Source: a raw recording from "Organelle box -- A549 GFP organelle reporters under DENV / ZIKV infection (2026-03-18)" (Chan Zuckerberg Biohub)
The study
Live A549 human lung adenocarcinoma cells, each well carrying one GFP-tagged organelle marker, were imaged in 3D every 6 h on a spinning-disk confocal, uninfected (two wells) or with Dengue or Zika virus. The collection allows organelles and cell shape to be compared across conditions.

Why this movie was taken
It is one of 9 Zika fields with this marker (well D4), not chosen for what it shows. Left: GFP-tagged ATG101, a marker for autophagosome formation sites, as a maximum projection that may not span the cells' whole depth, reduced in size, at gamma 0.7; the brightest parts can saturate. Right: label-free phase, one plane, reconstructed from brightfield. 0.353 µm per pixel. Four frames: 0, 6, 12 and 18 h after the first, which was taken a few hours after virus was added; exact delay and dose are not given. No channel reports which cells are infected. Cells can move, divide or detach unseen between frames. Bleaching, drift and focus are uncorrected. Fields of one well may overlap and are not independent replicates. Companion movies show uninfected and Dengue wells at the same fixed contrast.

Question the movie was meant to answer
Do the ATG101 signal and the cells' number, shape or phase appearance change over 18 h in a Zika-exposed well, and does any change differ from the uninfected wells?

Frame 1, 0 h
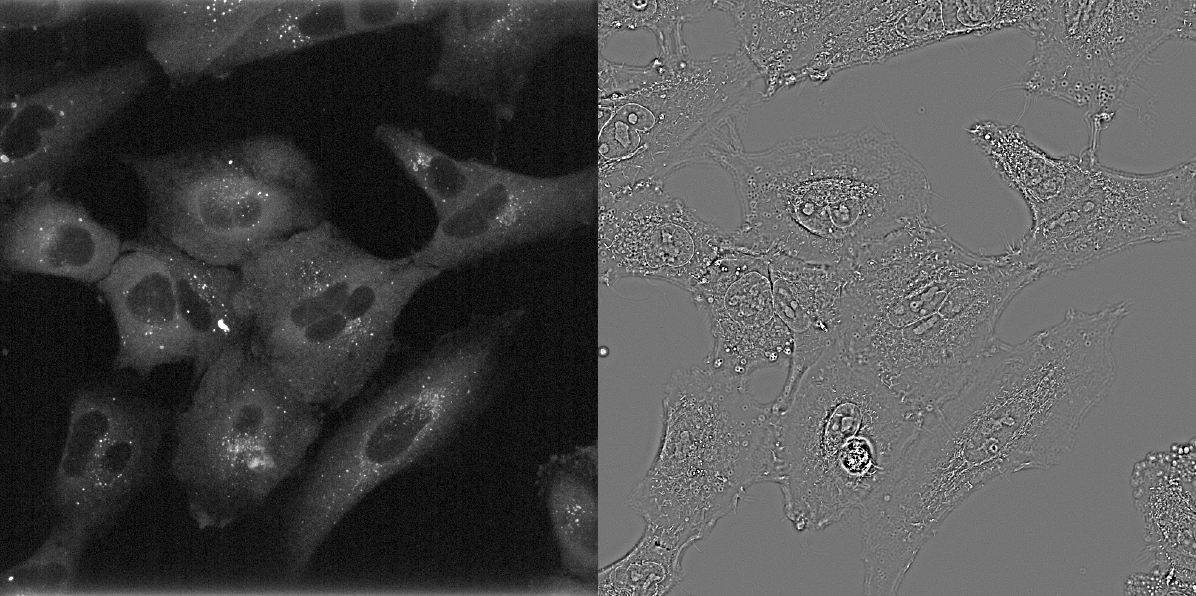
ATG101 works in the ULK1 initiation complex, where it pairs with ATG13 alongside FIP200. In fed cells the complex is mostly dispersed in the cytosol. When mTORC1 activity falls, it gathers on ER-associated sites where phagophores begin, so puncta report initiation sites rather than completed autophagy. Zika replicates on remodelled ER, but its effect on autophagy is disputed: NS4A and NS4B lowered Akt–mTOR signalling and raised autophagy in fetal neural stem cells, whereas another study found mTORC1 activated and autophagy suppressed in infected neuronal and glial cells (PMC8538649). Either direction is therefore possible here.

A few hours after virus addition, most of these A549 cells are well spread, adherent and in contact with neighbours, with gaps between groups. ATG101 fills the cytoplasm, is depleted from nuclei, and forms small puncta clustered beside them, consistent with some initiation already under way. Puncta number varies between cells. One cell holds a much larger, saturated body, possibly aggregated tagged protein. Another carries a refractile inclusion about 12 µm across beside its nucleus, overlapping irregular, partly ring-like ATG101; it could be an engulfed cell, a vacuole or a small rounded cell lying on top. Several cells have multiple or lobed nuclei, and the central group already shows nuclei pressed side by side with puncta on both flanks. A cell at the field's edge has a beaded, blebbing margin, which uninfected cells also show at this time. None of these features identifies infection; this is an early post-exposure state, not an uninfected baseline.

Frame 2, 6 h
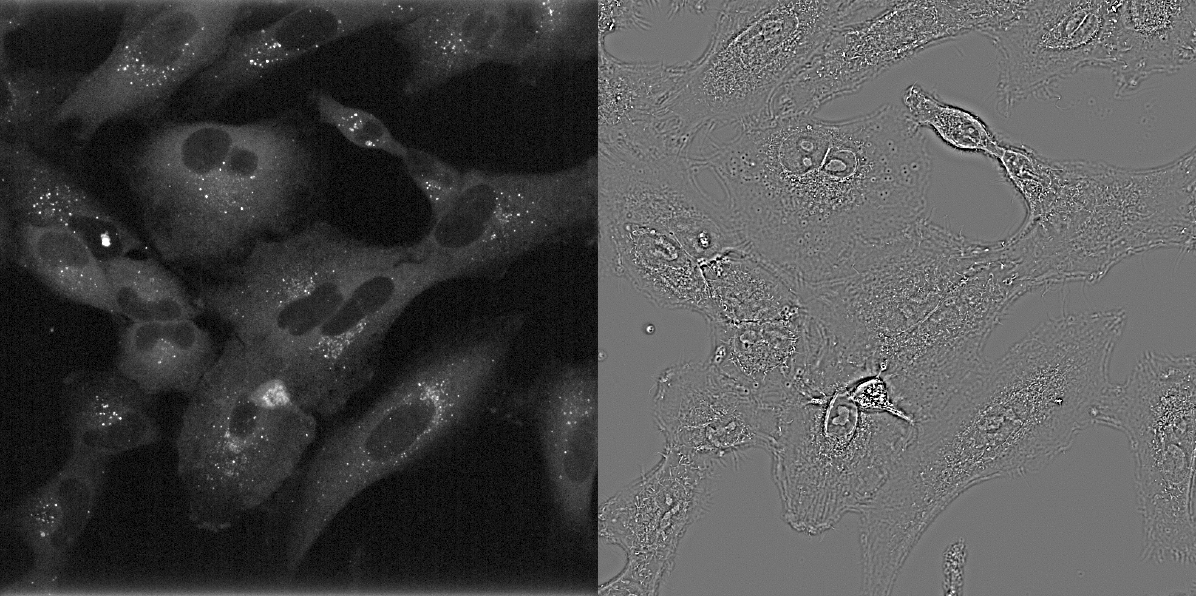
ATG101 still sits mainly in the cytosol, with puncta clustered beside nuclei. Some cells, including those along the upper edge, have more conspicuous puncta, but others keep sparse or fine ones. Puncta per cell-covered area stay much as before, about 21–23 per 1000 µm², so initiation varies cell by cell with no uniform rise after Zika exposure.

The cells have rearranged more, and at least two divisions were probably missed between frames. On the left, two smaller cells with mirrored, curved nuclei now lie pressed together where one cell with a single round nucleus stood. At the top, one spread cell has been replaced by two narrow, refractile cells joined by a thin neck, each with a nucleus and its own puncta, which fits daughters still linked after cytokinesis better than one cell shrinking under stress. The central nuclei still lie side by side, as they did at 0 h, with puncta on their outer flanks. What is probably the same saturated body has moved about 50 µm and now overlies a nucleus in projection, which fits a persistent aggregate carried by its host.

The refractile, ATG101-bearing structure has moved about 20 µm to the other side of its host's nucleus and become a compact, angular, brighter body with thin processes. That makes a small separate cell likely, either crawling over its neighbour or escaping from it. Most cells remain spread, so widespread cytopathic damage is not evident.

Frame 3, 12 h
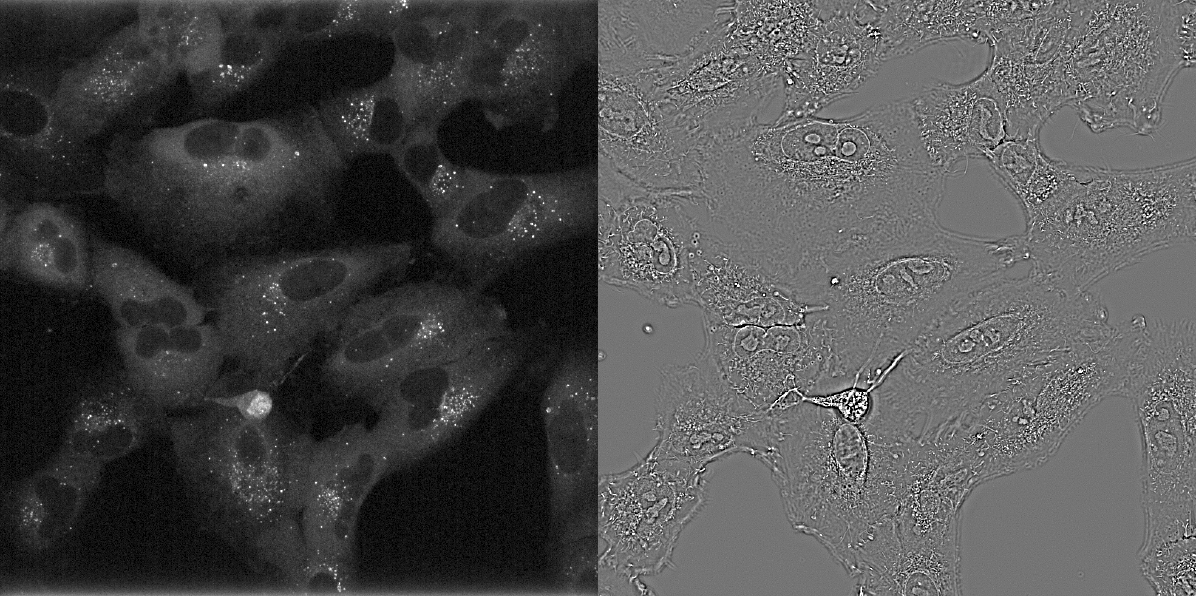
The cells keep spreading and rearranging, covering about 79% of the field against 71% at 6 h, and initiation stays patchy. ATG101 puncta are crowded beside the nuclei in many cells, while the large binucleate one still holds about 50 mostly faint puncta scattered through its wide cytoplasm, so there is still no shared response to Zika exposure.

The central side-by-side nuclei have moved apart into two spread cells, each with its own perinuclear cluster, so they belonged to separate cells or to a cell that finished dividing; the lower nucleus looks lobed or double. Below them, two cells with separate puncta clusters occupy the place of the single long spindle cell, probably after its unseen division. The two linked upper cells have flattened and remain neighbours, each with one nucleus and one dense cluster, which supports a completed division. The left pair stays pressed together, with mirrored two-lobed nuclei.

The angular ATG101-rich body has rounded up and keeps thin processes, making a small or retracting cell more likely than engulfed material. Its higher brightness may partly reflect thickness, since its outline is slightly smaller. The saturated body is no longer visible: it was cleared, shed or carried out of view, so a persistent aggregate is less certain. Widespread cytopathic damage remains absent.

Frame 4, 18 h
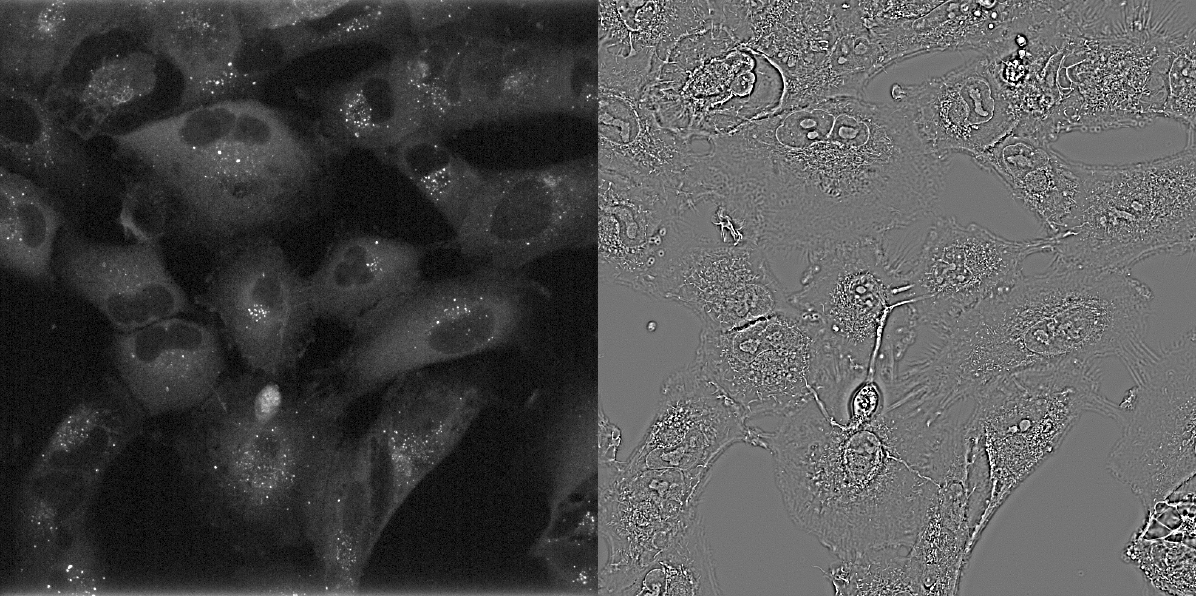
The strongest new change is the appearance of clear cavities around or in a few cells. At the upper left, a cell that was elongated at 12 h is now compact and refractile, and an ATG101-poor crescent encloses it within a region about 40 µm wide with a sharp phase border. Part of that space was a cell-free gap at 12 h, so fluid trapped between a retracting cell and its neighbours is possible, as are cell-in-cell uptake and vacuolation. The lower-right corner cell holds several clear compartments. Zika causes ER-derived vacuolation followed by paraptosis-like death in infected cells elsewhere (PMC6971992). A second field of this Zika well gains similar compartments over this interval, whereas three uninfected fields show none as clear, so a link with exposure is plausible but not proven. The cavities carry no continuous ATG101 coat, which gives no sign that they are enlarged initiation sites.

A cluster of strongly refractile globules has also appeared over the upper group, perhaps a blebbing or dying cell. Elsewhere, initiation remains patchy. The lower central cell's puncta now line its nucleus, while two smaller cells with compact clusters occupy its upper partner's place, probably after an unseen division. The rounded, ATG101-rich cell still holds its signal and long processes, so it has not visibly lysed.

Damage thus looks focal. In A549 cells given Zika at one infectious unit per cell, rounding began around 24 h (PMC9431523), so widespread loss need not be expected yet.

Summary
ATG101 works in the ULK1 complex that starts phagophores; its puncta mark initiation, while the diffuse cytosolic pool is a reserve. At 0 h, spread, adherent A549 cells already held variable perinuclear puncta. Clusters became conspicuous in some cells at 6 and 12 h, but puncta per cell-covered area stayed near 22 per 1000 µm² throughout. The large binucleate cell kept about 50, mostly faint. Cells migrated and the covered area rose from 65% to 82%, probably partly through division, although identities are uncertain across 6 h gaps. Likely divisions before 6 h gave a left pair with mirrored nuclei, which stayed together, and two linked refractile cells at the top, which flattened by 12 h; the spindle cell probably divided before 12 h. The central side-by-side nuclei were already present at 0 h and separated by 12 h. An ATG101-rich body was partly ring-like at 0 h, angular with processes at 6 h, rounded by 12 h and still held signal at 18 h. Clear cavities appeared in two places at 18 h, while most cells stayed spread.

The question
This movie answers the question partly. ATG101 puncta change in number and arrangement within individual cells, without a synchronous rise or loss. Cell number does not obviously fall, though migration across the field edges prevents a division rate. Shape changes are mostly migratory, division-related or local. The clearest phase change is cavity formation at 18 h.

Compared with three uninfected fields from two wells, growth is similar: their covered area rose from 49–61% to 81–87%. Two features differ modestly. Puncta per covered area held nearly steady in three Zika fields (0–7% lower at 18 h) but fell 15–33% in the uninfected ones. The fraction of the field with extreme phase contrast rose 1.6–2.2-fold between 12 and 18 h in the Zika fields, against 1.1–1.4-fold in the uninfected ones. All three Zika fields share one well, so well, density, thickness or focus could explain this, and no marker shows which cells are infected. Lack of widespread damage could mean few infected cells, early infection or tolerance. Steady puncta would not exclude altered autophagic flux.

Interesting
1. The upper-left crescent at 18 h surrounds a compact, puncta-containing cell. This could be virus-associated vacuolation, one cell inside another, or space left as the cell retracted; part was a cell-free gap at 12 h. A second Zika field also gained clear compartments by 18 h. The cavities are clear, their cause very uncertain. Membrane, ER and endosome labels with viral-protein staining and 3D imaging would separate these options.

2. The ATG101-rich body beside one host may be an engulfed cell that escaped, or a small cell passing over it. Continuity from 0 to 6 h is moderately likely; viability is unproven. Imaging every few minutes with distinct membrane labels and a death dye would test this.

3. The large binucleate cell keeps a similar number of puncta through 18 h, while the upper daughter cells concentrate theirs at roughly one and a half to two times its 0–12 h density. Ploidy, cell size or tagged-protein level could set how initiation sites are spread. Confidence is low with so few cells. Puncta per cytoplasmic volume, DNA content and LC3 flux with and without bafilomycin could be compared across many cells.

